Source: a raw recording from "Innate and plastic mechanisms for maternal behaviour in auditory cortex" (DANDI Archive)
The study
Pup mice away from the nest emit ultrasonic distress calls, and virgin females can learn to retrieve them while co-housed with a mother and litter. The authors image calcium in excitatory or inhibitory neurons of female auditory cortex during pure tones, recorded pup calls and calls morphed in tempo, asking how much sensitivity to calls is innate and how experience and oxytocin shape it.

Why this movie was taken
It is one of many recordings made across mice, stages and sound sets to compare neural responses; it was not chosen for its content. This virgin female (C57BL/6) was co-housed during playback of slowed calls and imaged in vivo 24 h after first retrieving pups. Calls with changed inter-syllable interval were played; sound times are not stored. Two-photon imaging, one grey panel: an indicator (type not recorded) in excitatory neurons, brighter as calcium rises with firing. The clip is raw frames 127-360 of 420, 232 frames at about 3.9 per second, 0 to 59.14 s. A 3-frame running mean (0.8 s) blurs fast events; light smoothing, fixed contrast, 1.5-fold enlargement. Motion and bleaching are uncorrected; scale and depth are not recorded; orientation may be rotated or mirrored.

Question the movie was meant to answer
Do excitatory neurons change in brightness while morphed calls are played, and if so which cells, when and how strongly?

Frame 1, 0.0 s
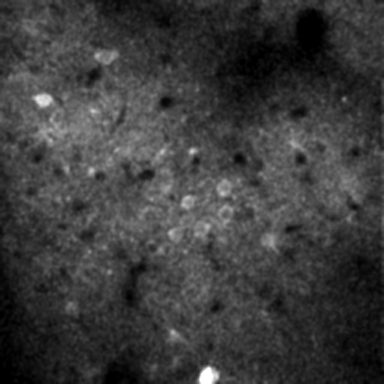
Excitatory neurons of the auditory cortex lie here within a dense felt of dendrites and axons, the neuropil, whose indicator gives the diffuse, grainy glow between cell bodies. A cluster of cells near the centre appears as rings: the indicator fills the cytoplasm but is largely kept out of the nucleus, as expected for many genetically encoded calcium sensors in healthy cells. The dark round and elongated gaps are probably blood vessels, which carry no indicator, and some may be unlabelled cell bodies.

When such a neuron fires, voltage-gated channels admit calcium, the indicator brightens within a fraction of a second, and the signal then fades over a second or so as pumps and buffers clear the ion. In awake rat auditory cortex a sound drove high firing in fewer than 5% of neurons at any instant (PMC2214813), so I would expect few cells to respond to any one call. The experiment asks whether calls with altered syllable spacing drive these cells in a female that began retrieving a day earlier.

For now most cells sit near a dim level that looks like rest. Two bodies look filled throughout: a very bright one cut by the edge of the field, whose display is saturated, and another bright one well inside it. They could be firing, or simply overloaded with indicator or unhealthy. A single frame cannot separate these; only change over time can.

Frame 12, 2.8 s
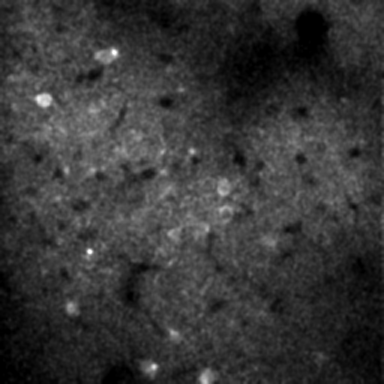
A few neurons and processes are changing their calcium while most of the population stays near rest. The very bright body at the field's edge fades over roughly two to three seconds, as expected when firing stops and pumps clear calcium; that favours recent activity over simple indicator overload. Its neighbour brightens from about 0.5 s, peaks near 1.8 s and is still raised, while the other filled cell barely changes and remains ambiguous.

A compact spot, much smaller than a soma, lights up near 1 s and is still bright, briefly with a faint process beside it. It is probably a dendrite crossing the plane, carrying calcium from back-propagating spikes or local input. A similar spot appears late on one side of an upper cell body, perhaps another dendrite. Thin processes in the opposite part of the field brighten near 1.5 s and fade by 2.3 s.

Three cells that began moderately raised decline over the same two seconds: one central ring, a body beside the cluster with a stubby process, and an elongated body beside a distant dark gap. Neighbouring rings persist, so falling calcium is likelier than a general shift in depth. Onsets elsewhere are staggered, and none can be tied to calls without sound times.

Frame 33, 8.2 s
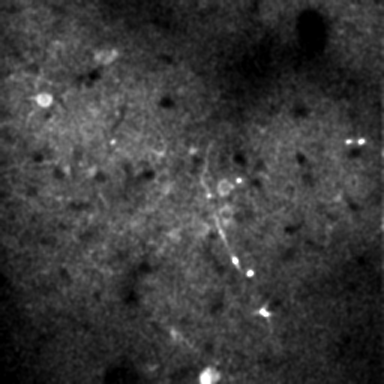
A set of aligned processes, probably dendrites, takes up calcium almost at once. Between about 7.5 and 8.2 s a long thin process beside the central rings lights up, with bright spots continuing its line and a short-armed spot that looks like a branch point. The resting rings stay in place, so a shift in depth is unlikely. One neuron with its soma outside this plane may be firing a burst or dendritic spike, its branches visible only where they cross the plane; several neurons or beaded axons remain possible. Two spots flanking the upper ring start earlier, from about 7 s, so they probably have another source.

Earlier, the bright filled cell inside the field fires for the first time. It brightens abruptly at 3.3-3.6 s, saturates with a thin process lit beside it, peaks near 4.1 s and falls back by about 5.5 s to a level slightly above where it began. It is therefore active, not merely overloaded. The tissue moves slightly at 4 s, but the rise starts first and outlasts that movement.

The spot on the upper cell peaks at about the same time, with a fine process and another spot beside it, then fades, consistent with a dendritic transient. The very bright edge cell rises again by 4.6 s and once more near 8 s, supporting repeated activity. The isolated compact spot is nearly gone by 3.6 s.

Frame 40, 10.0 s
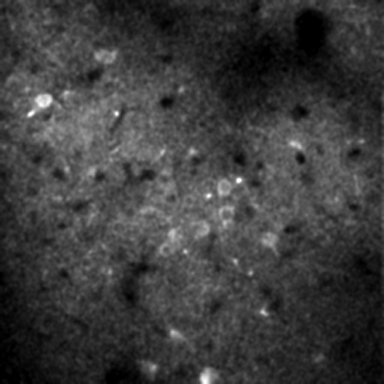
The dendrites that lit up together now clear their calcium together. The long process peaks around 8.4 s and is gone by 9.2 s, while its brightest spots, the branch-point-like spot and the distant pair fade more slowly over the next second. This shared decay strengthens the case for one neuron's branches, without proving it. The two compact spots flanking the upper central ring remain bright, which fits their separate source.

Activity then appears in cell bodies. A ring-shaped neuron at the lower end of the central cluster brightens from 8.7 s, peaks near 9.2-9.5 s and is already dimming at 10.0 s, as neighbouring bodies, the elongated body beside the distant dark gap and the body beside the cluster with its stubby process begin to rise. The nucleus stays dark in that first ring, suggesting a healthy cell firing a brief burst. A stubby process touching the bright filled cell also lights by 10.0 s, but that soma stays at its usual level, so the process may belong to a neighbour or be active locally. This loose clustering could reflect shared input, sound-driven or spontaneous.

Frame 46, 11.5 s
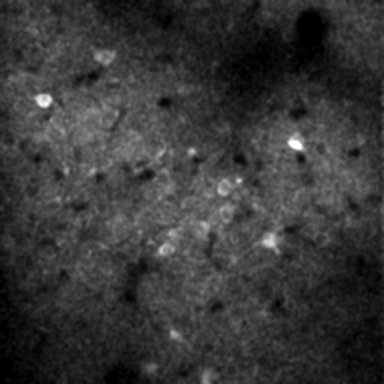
One neuron fires twice in quick succession while two others become active together. The ring-shaped cell at the lower end of the central cluster, which had just peaked near 9.2 s, takes up calcium again at 10.5 s, more strongly, peaks near 11.0 s and has lost about half of that rise by 11.5 s, probably after a second brief burst; its dark nucleus suggests a healthy cell.

The compact elongated body beside the dark gap, possibly a soma or thick dendrite, and the cell beside the cluster with its stubby process both begin to rise at about 10 s. The cell beside the cluster climbs gradually, and a second, thin process, probably its dendrite, becomes faintly traceable toward the cluster. The elongated body pauses, then brightens sharply at 11.0 s; both are near their peaks at 11.5 s. They had also been raised together in the first two seconds, so common input is possible.

Meanwhile, the process touching the filled cell goes dark by 10.8 s while that soma barely changes, weakening the idea that this signal came from that cell's spikes. The spots flanking the upper ring both fade, one sooner than the other. This mixture of separate and shared onsets fits sparse firing with some common drive, sound-driven or spontaneous.

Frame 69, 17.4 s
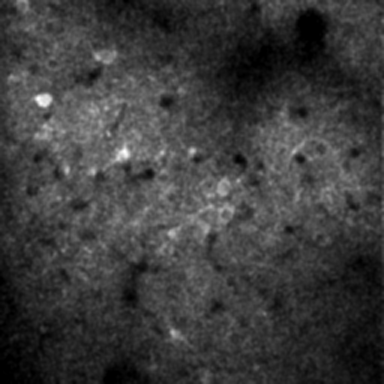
The active pair clears its calcium, and activity passes to other cells. The elongated body beside the dark gap and the cell beside the cluster fall by half at about 13 s, side by side, and are near background by about 14.5 s, as expected when firing stops and calcium is pumped out.

Different neurons and processes then take their turn. Near 14.3 s the bright filled cell brightens again, more weakly than at 4 s, as the stubby process against it and nearby spots light up. This time soma and process rise and fall together, so the process may be its own dendrite after all, although it lit without the soma at 10 s. The very bright edge cell flares at about the same moment, a fourth and smaller time. A body just below the filled cell brightens by 15.4 s and fades. A ring-shaped cell near the large dark gap is visible at 16.4 s and gone a second later.

By 17.4 s a previously dim body with a process brightens sharply, and another ring and a thin process emerge in the central cluster as surrounding neuropil rises modestly. This could be shared input to several cells, sound-driven or spontaneous.

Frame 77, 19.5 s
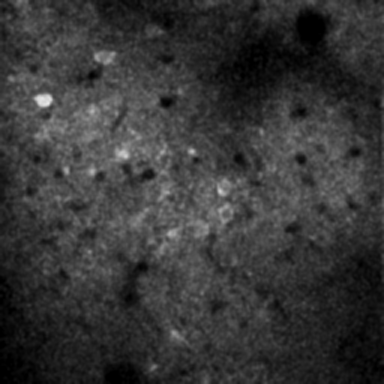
The shared rise in calcium peaks and then clears, leaving a few neurons still raised. The body with a process brightens further to a peak near 17.8 s, stays high at 18.2 s and is much dimmer by 19.5 s, consistent with a short burst followed by calcium removal. Several compact spots around it flash at 17.7-18.2 s and fade, and another appears nearby at 18.4-18.7 s. They are probably dendrites crossing the plane, but their different timing argues against one source for all of them. A cell in a corner of the field also brightens and fades; the earlier edge cell stays dark.

The neuropil glow and the curved process near a distant dark gap decline over the same period, as does the thin process in the central cluster. This overlap across separated areas fits common input better than activity in one cell at a time, though a slight depth shift may contribute. Two central rings persist, and the bright filled cell barely changes. By 19.2-19.5 s a faint body and a separate small spot emerge elsewhere.

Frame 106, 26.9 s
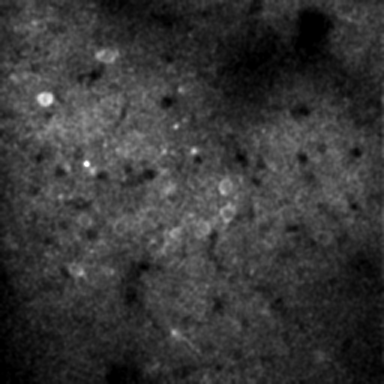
Individual neurons again fire in sequence. A compact soma or thick dendrite is very bright at 20.7 s and back near rest by 22.0 s. The neighbour of the former edge cell fires again, peaking near 21 s and clearing by about 24 s. The lower of the two persistent central rings takes up calcium strongly at 21.8-22.3 s while its upper neighbour hardly changes; it has mostly cleared by 24.3 s, its dark nucleus retained. That selectivity argues for its own spike burst rather than shared drive.

Small bright spots come and go at separate sites, one briefly joined by a short process at 23.0 s; they are probably different dendrites crossing the plane.

Late on, the tissue steps sideways, at about 26-27 s, as more faint rings appear together and dark vessel outlines change, so a small depth shift probably reveals resting cells. A dim body on the far side of the large vessel-like gap from the central cluster appears in the same moment, and its rise to about 26.4 s could be weak firing or refocusing. The bright filled cell's centre is at most faintly darker than its rim, unlike the clear rings, so indicator in its nucleus remains possible.

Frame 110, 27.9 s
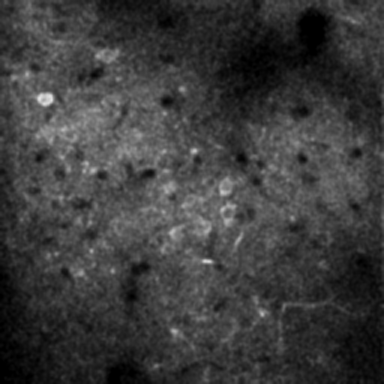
Several thin processes become visible almost together, through either a shared calcium rise or a small shift in depth. A long, sharply bent process with a fork appears faintly along its length at 27.4 s and strengthens by 27.9 s, as do two short segments below the central rings. A bright spot with a faint process beside the bent one joins by 27.9 s, at the site of the branch-point-like spot of 8 s. These are probably dendrites or axons; the continuous path of the bent process suggests a single neurite, but nothing visible links it to the others.

Over the same frames, two compact spots near the dark gaps fade away, new dark gaps sharpen beside the lower persistent ring, and neighbouring rings change outline. That exchange points to tissue movement as at least part of the cause. The sideways step was nearly complete by 26.7 s, before these processes appeared, so a slower drift in depth or real calcium entry must account for them. Whether the processes fade while the gaps stay put would help decide.

The bright filled cell's centre is only a few per cent dimmer than its rim, against roughly a quarter in the lower ring, so its nucleus may still hold indicator.

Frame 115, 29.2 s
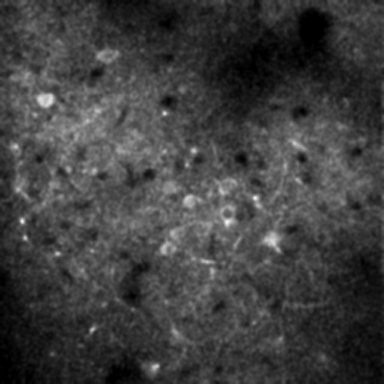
A neuron beside the central cluster begins to fire again while the tissue shifts slightly in depth. Its body is barely discernible at 28.4 s, emerges at 28.7 s and is much brighter by 29.2 s, with its stubby process, probably a proximal dendrite; it is the cell that fired at 10-12 s. A central ring that had sunk into the neuropil near 2 s also takes up calcium, its whole body about twice as bright at 29.2 s as at 27 s, so firing is likelier there than refocusing alone. A compact spot near the lower persistent ring and a curved process nearby join late, but nothing visible connects them to either cell. Two spots at the opposite side of the field appear from 28.7 s, while another beside a dark gap peaks around 28.4-28.7 s and fades, so timing differs between sites.

The bent process loses its fork and most of its descending limb first, leaving the straight segment faint: a calcium decline or a tilt out of the plane. Movement is clear in other cells: one central ring dissolves, and the tissue is now displaced furthest from where it began, so some of these simultaneous changes are probably refocusing.

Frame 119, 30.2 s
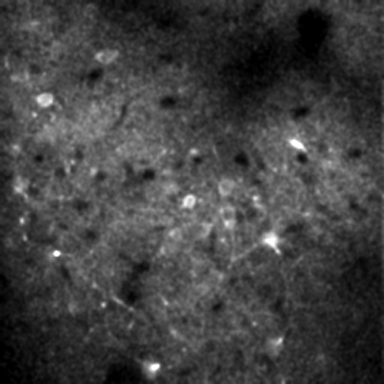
The neuron beside the central cluster keeps accumulating calcium, which fits continued firing. Its soma and stubby dendrite brighten through 30.2 s, and a long thin process, barely traceable at 30.0 s, then runs from the soma toward the cluster. This is probably a dendrite or axon of the same cell. It meets a fainter line descending from the lower persistent ring, but a meeting in one plane could be a branch point or a simple crossing, and is not evidence of a synapse.

The compact elongated body beside the distant dark gap rises slowly at first, then sharply at 30.0-30.2 s: the same partner that rose with this cell at 10-11 s. The reactivated central ring is a third strongly active neuron, brightening steadily with its nucleus still darker. The neighbour of the former edge cell and a distant spot brighten from about 29 s, so onsets are staggered by up to a second. The spot near the lower ring fades only at the end.

Tissue movement still contributes: a dark gap beside the firing cell widens, and the two short segments and the last of the bent process disappear meanwhile, so their loss remains ambiguous.

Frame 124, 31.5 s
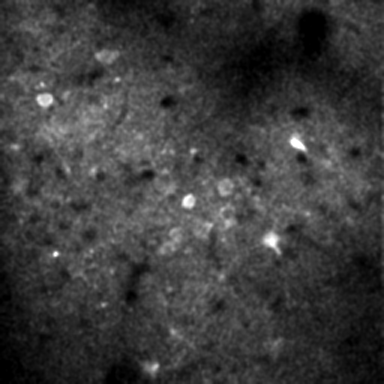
Three neurons hold their calcium high, so they are probably still firing or have only just stopped: the cell beside the central cluster, the elongated body beside the distant dark gap, and the reactivated central cell, which saturates until its dark centre is lost. The long process of the cell beside the cluster fills further at first: by 30.5-30.7 s it continues past the meeting point to a small bright spot. The meeting point is therefore not where it ends, and a simple crossing is somewhat more likely, although a branch remains possible.

By 31.0 s that process has broken into faint spots, while soma and stubby dendrite stay bright. Thin neurites have a large surface for their volume and can clear calcium faster than a soma. However, pale cell bodies emerge nearby at the same time as the tissue drifts back toward its earlier position, so a small depth shift probably contributes.

Elsewhere, the neighbour of the former edge cell declines from 30.5 s, and the spots at the opposite side of the field vanish by about 31 s. A separate forked process peaks near 30.7-31.0 s, then dims.

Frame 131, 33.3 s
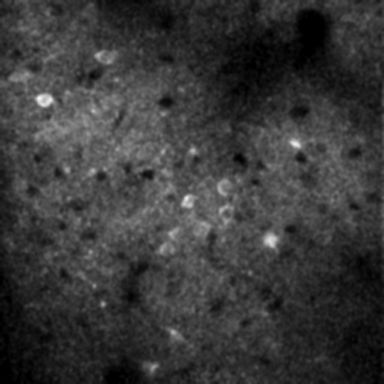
All three strongly active neurons are now clearing calcium, probably because their firing has stopped and pumps are removing the ion. The elongated soma or dendrite beside the distant dark gap holds its signal until about 32.5 s, then dims quickly and is only a small, moderately bright core by 33.3 s. The cell beside the cluster fades more gradually. Its stubby dendrite is still distinct at 32.3 s but barely traceable by 33.3 s, while its soma stays raised, which again fits faster clearance from a thin neurite. The central cell dims over the same period and its darker centre returns.

Small depth movement probably contributes too, as neighbouring rings show clearer nuclei. Because those resting rings stay visible as the active cells fall, movement alone is a poor explanation for the decline.

An isolated compact spot, probably a dendrite, fades by 32.8 s. A small cell with a tail-like process nearer the field's edge stays visible, but it has done so since the start, so it says nothing about lasting activity.

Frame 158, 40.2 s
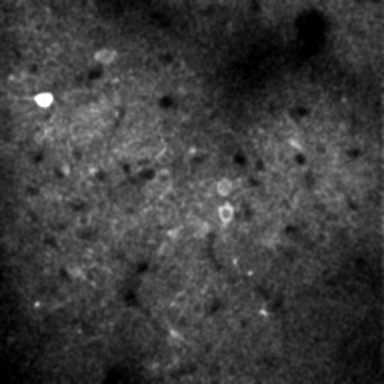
A previously dim neuron fires strongly, then several neurons and dendrites become active within about a second. The first, in the part of the field beyond the large vessel-like gap from the central cluster, is inconspicuous at 34.3 s and saturated at 35.6 s, with fine dendrites radiating from its soma. It is much dimmer by 36.9 s and nearly at rest by 38.9 s, as expected from a brief spike burst followed by calcium clearance. A thin process beside the large dark gap in a corner of the field lights over 34.8-36 s. It also appeared near 13 s without this cell, so their overlap is weak evidence of shared input. The elongated body, not yet cleared, rebounds briefly at 36 s.

The bright filled cell, which already surged at 4 s, rises again at 36.6 s and then saturates by 40.2 s with the same thin process lit beside its soma. The lower persistent ring rises with it, nucleus still dark. From about 39.4 s three aligned spots glow faintly where the dendrites of 8 s ran, so that set is active again. Saturation hides the bright cell's centre, so this says nothing about its nucleus.

Meanwhile the earlier firing cell beside the cluster and the central ring fade away by 36.9 s.

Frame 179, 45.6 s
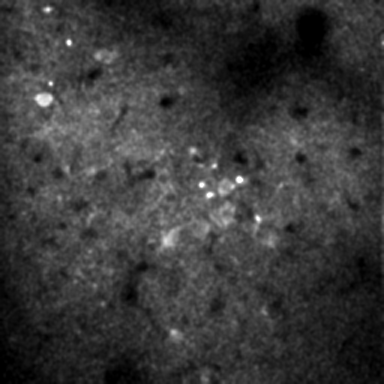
Calcium activity passes from cell bodies to groups of fine processes. From 40.4 s two neurons rise together: the elongated body beside the distant dark gap and the cell beside the central cluster with a stubby dendrite. They are the pair active near 11 and 30 s, so their repeated overlap favours shared input or a common drive. Both have lost half of the rise by about 43.7 s, while a central cell brightens only around 41.0 s and the lower ring settles.

Three aligned spots below the cluster, faint at 40.2 s and absent at 41-42 s, flash together at 43.0-43.8 s and are nearly gone by 45.6 s. A thin line joins the nearest one toward the lower ring at 43.8 s. They retrace the dendrite set that lit at 8.2 s, so one source is now well supported, without identifying its soma.

Spots around the upper ring then brighten sharply by 44.5 s, one lagging, and stay high at 45.6 s; the two main flanking spots also lit at 8-10 s. They are probably cross-sectioned dendrites of deeper cells, since the ring barely changes. By 45 s a soma at the cluster's lower end with a thin process, and a few spots around the bright filled cell, have joined. That cell falls from about 42 s and is near its usual level by 45.6 s, faster than very slow clearance would predict.

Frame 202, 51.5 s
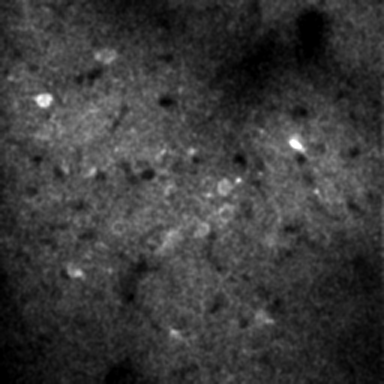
The probable dendrites around the upper central ring take up calcium again, within three seconds of their last rise. Its spots all dim by 46.6 s, rise together at 47.6 s, then separate: two are lost by about 49 s, while the other pair fades slowly to 51.5 s. The repeated joint rise favours one neuron or shared input. A distant spot beyond the bright filled cell follows the same dip and return, favouring shared input, though brief depth movement could mimic it. The ring itself hardly changes.

A soma at the cluster's lower end brightens again at 47.6-48.6 s, with a compact spot and a thin, probable neurite beside it, then dims by 49.4 s, consistent with a brief burst. The neuron with radiating dendrites that flared at 35.6 s becomes active twice more, moderately, peaking near 47.4 and 50.9 s. The bright filled cell has returned to its usual level.

At 51.5 s the elongated body beside the distant dark gap surges from a faint glow at 50.4 s, and a pointed body beyond the cluster appears faintly. The usual partner beside the cluster is not raised at this moment, so the two need not start together.

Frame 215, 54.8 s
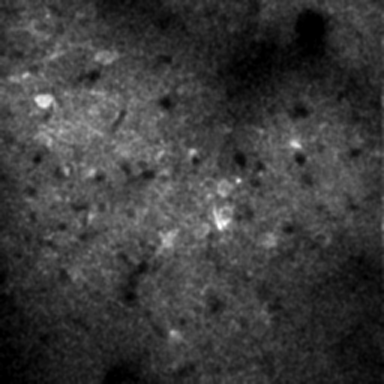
The neuron beside the central cluster fires while the elongated body beside the distant dark gap is still active, so their pairing appears a fourth time. Its soma and stubby dendrite emerge at 52.0 s, rising about a second after the partner, peak near 53.3 s and are almost gone by 54.8 s. The partner also falls sharply after 53.8 s. Repeated pairing supports a common drive, but the onset lag differs each time, from almost none to about a second with either one leading, which argues against one cell simply driving the other.

By 53.8 s two converging processes, absent at 53.3 s, take up calcium against the lower persistent ring and stay bright. They are probably dendrites of a neighbouring or deeper cell, since the ring brightens much less and keeps its dark nucleus.

By 54.8 s fine processes and the neuropil around the bright filled cell brighten broadly, suggesting shared input, while its soma changes little. A slight depth shift may contribute.

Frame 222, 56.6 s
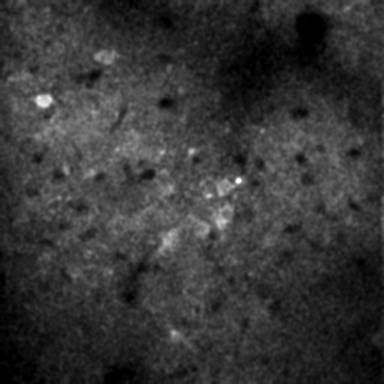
The shared calcium rise around the steady cell collapses within about a second, and activity returns to the probable dendrites around the upper central ring. The fine processes and surrounding neuropil fade between 55.0 and 55.8 s, while the steady cell stays bright. Brief common input ending would explain this, but changing cell outlines mean that a small depth shift may also have moved thin branches out of the plane.

Two compact spots flanking the upper ring then rise together from 55.3 s, as they did at 47.6 s, while the ring changes much less. One fades after 56.1 s and the other stays very bright. This repeated joint onset strengthens the case for one deeper neuron or shared input; the unequal decay could reflect different branch thickness or local activity.

The converging processes against the lower ring lose most of their signal, and the elongated body beside the distant dark gap finishes clearing by about 55.8 s. Its partner beside the cluster is also back near background.

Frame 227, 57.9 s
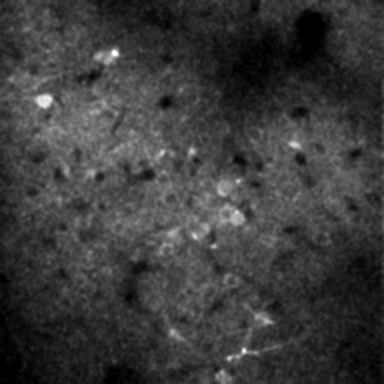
Two things probably happen together: a burst of calcium in the region beyond the central cluster, and a small depth shift. From 57.3 s a pointed body, probably a soma or proximal dendrite, and a branched process emerge there, both much brighter by 57.9 s. The body is the one that appeared faintly near 51.7 s, so it has now become active twice. A thin branch runs from near that body to a very bright branch point, where a longer neurite crosses. One neuron could supply all of it, but the join could also be a crossing.

The elongated body beside the distant dark gap rises again from about 57.3 s, this time without its partner beside the cluster. A cell abutting the lower persistent ring appears as a faint ring at 57.6 s and is bright throughout at 57.9 s, so calcium entry is likely. The compact spot on the upper cell near the bright filled cell, last bright near 4 s, flares again at 57.6 s, while the spot flanking the upper ring finally clears.

These near-simultaneous onsets suggest shared input, but new resting rings and sharper dark gaps appear too, so refocusing may exaggerate the synchrony.

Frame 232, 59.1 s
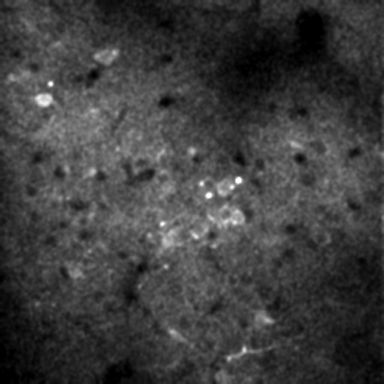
The probable dendrites around the upper central ring take up calcium together again, while the burst beyond the cluster subsides. Two spots on one side and one on the other rise from 58.4 s and are very bright by 58.9 s, yet the ring hardly brightens. A spot beside the bright filled cell joins at 58.6 s, as the same spot did near 45 s when these dendrites were also active; this recurrence favours shared input or one widely branched source.

Refocusing remains a serious alternative, because resting rings beyond the cluster vanish and the cell abutting the lower ring regains a dark centre over the same frames. The dimming of the flanking spots by 57.9 s may therefore not have been pure clearance.

The elongated body dims by 58.9 s. The branched process loses its link to the pointed body but keeps its long neurite, so one neuron remains unproven. A lower cluster cell and nearby spot brighten late.

Individual neurons and dendrites clearly change, but without sound times none can be called call-responsive.

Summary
Excitatory neurons in auditory cortex admit calcium when they spike. The indicator brightens, then fades as pumps and buffers clear the ion. Most labelled cells stayed near rest as dim rings with dark nuclei, while small, changing subsets became active, often the same ones again. A cell beside the central cluster and an elongated soma or dendrite beside a distant dark gap rose and fell together at about 11, 31, 41 and 52-53 s; a central cell joined them at 29-34 s. Three aligned spots on a thin process, probably one neuron's dendrites, lit together at 8.2, 40 (weakly) and 43.5 s. Compact spots around the upper central ring lit at 8-10, 44.5, 47.6, 55.3 and 58.6 s. Other cells fired alone, such as the lower ring at 22 s and a previously dim cell at 35.6 s. A bright, filled-looking cell surged at 4 and 40 s, with smaller rises at 14 and 36.6 s. Several sites and the neuropil rose together near 17.5 s. Small tissue shifts, clearest at 26-31 s and 57.3-59.1 s, contributed to some apparent changes.

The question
The movie answers this partly. Excitatory neurons do change brightness: the paired cells (11, 31, 41, 52 s), the body with a process (17.4-17.9 s), the lower ring (22 s), the radiating cell (35.6 s), the bright filled cell (4, 40 s) and the probable dendrites. Several go from near background to display saturation within about a second, while many rings barely change. Strength is only relative, because the display saturates and motion is uncorrected. Times are uncertain by about 0.8 s. Whether any change is a response to morphed calls is not answered: sound times are missing, so evoked and spontaneous activity cannot be separated.

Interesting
1. The cell beside the cluster and the elongated body became active together four times, in time slots about 10 s apart with one slot skipped (correlation 0.88, against at most 0.36 when one trace is shifted in time). Another call recording of the same field shows the same pair at about 2, 12, 22 and 43 s (0.84), and the onsets of the cell beside the cluster in the two recordings fit a spacing near 10 s (chance about 1%, but tested after seeing the pattern). During pure tones the cell beside the cluster fired clearly only twice, 19 s apart. A repeating sound cycle or a slow network rhythm could explain this. Confidence is high for the pairing and low for the cause. Aligning motion-corrected traces to stimulus times and silent trials would decide.

2. The two main spots flanking the upper ring rose together repeatedly while its soma hardly changed (0.94), and the three aligned spots did so as a separate set (0.94-0.96). During tones both sets recurred as units; in the other call recording only the three-spot set was active. Each set is therefore probably the dendrites of one neuron outside the plane. Confidence is moderate: shared input or refocusing is not excluded. Fast volumetric imaging with sparse labelling and a calcium-independent second label would test this.

3. The bright filled cell fires, yet its centre is almost as bright as its rim. In other cortical neurons, nuclear filling by a GCaMP indicator goes with weaker responses (PMC9699699), though this indicator's type is not recorded. Its 40 s surge took about five seconds to clear, longer than at 4 s; prolonged firing or strong buffering could explain that. Confidence is high for the firing, low for the cell's health. Targeted recording of its spikes during imaging would decide.

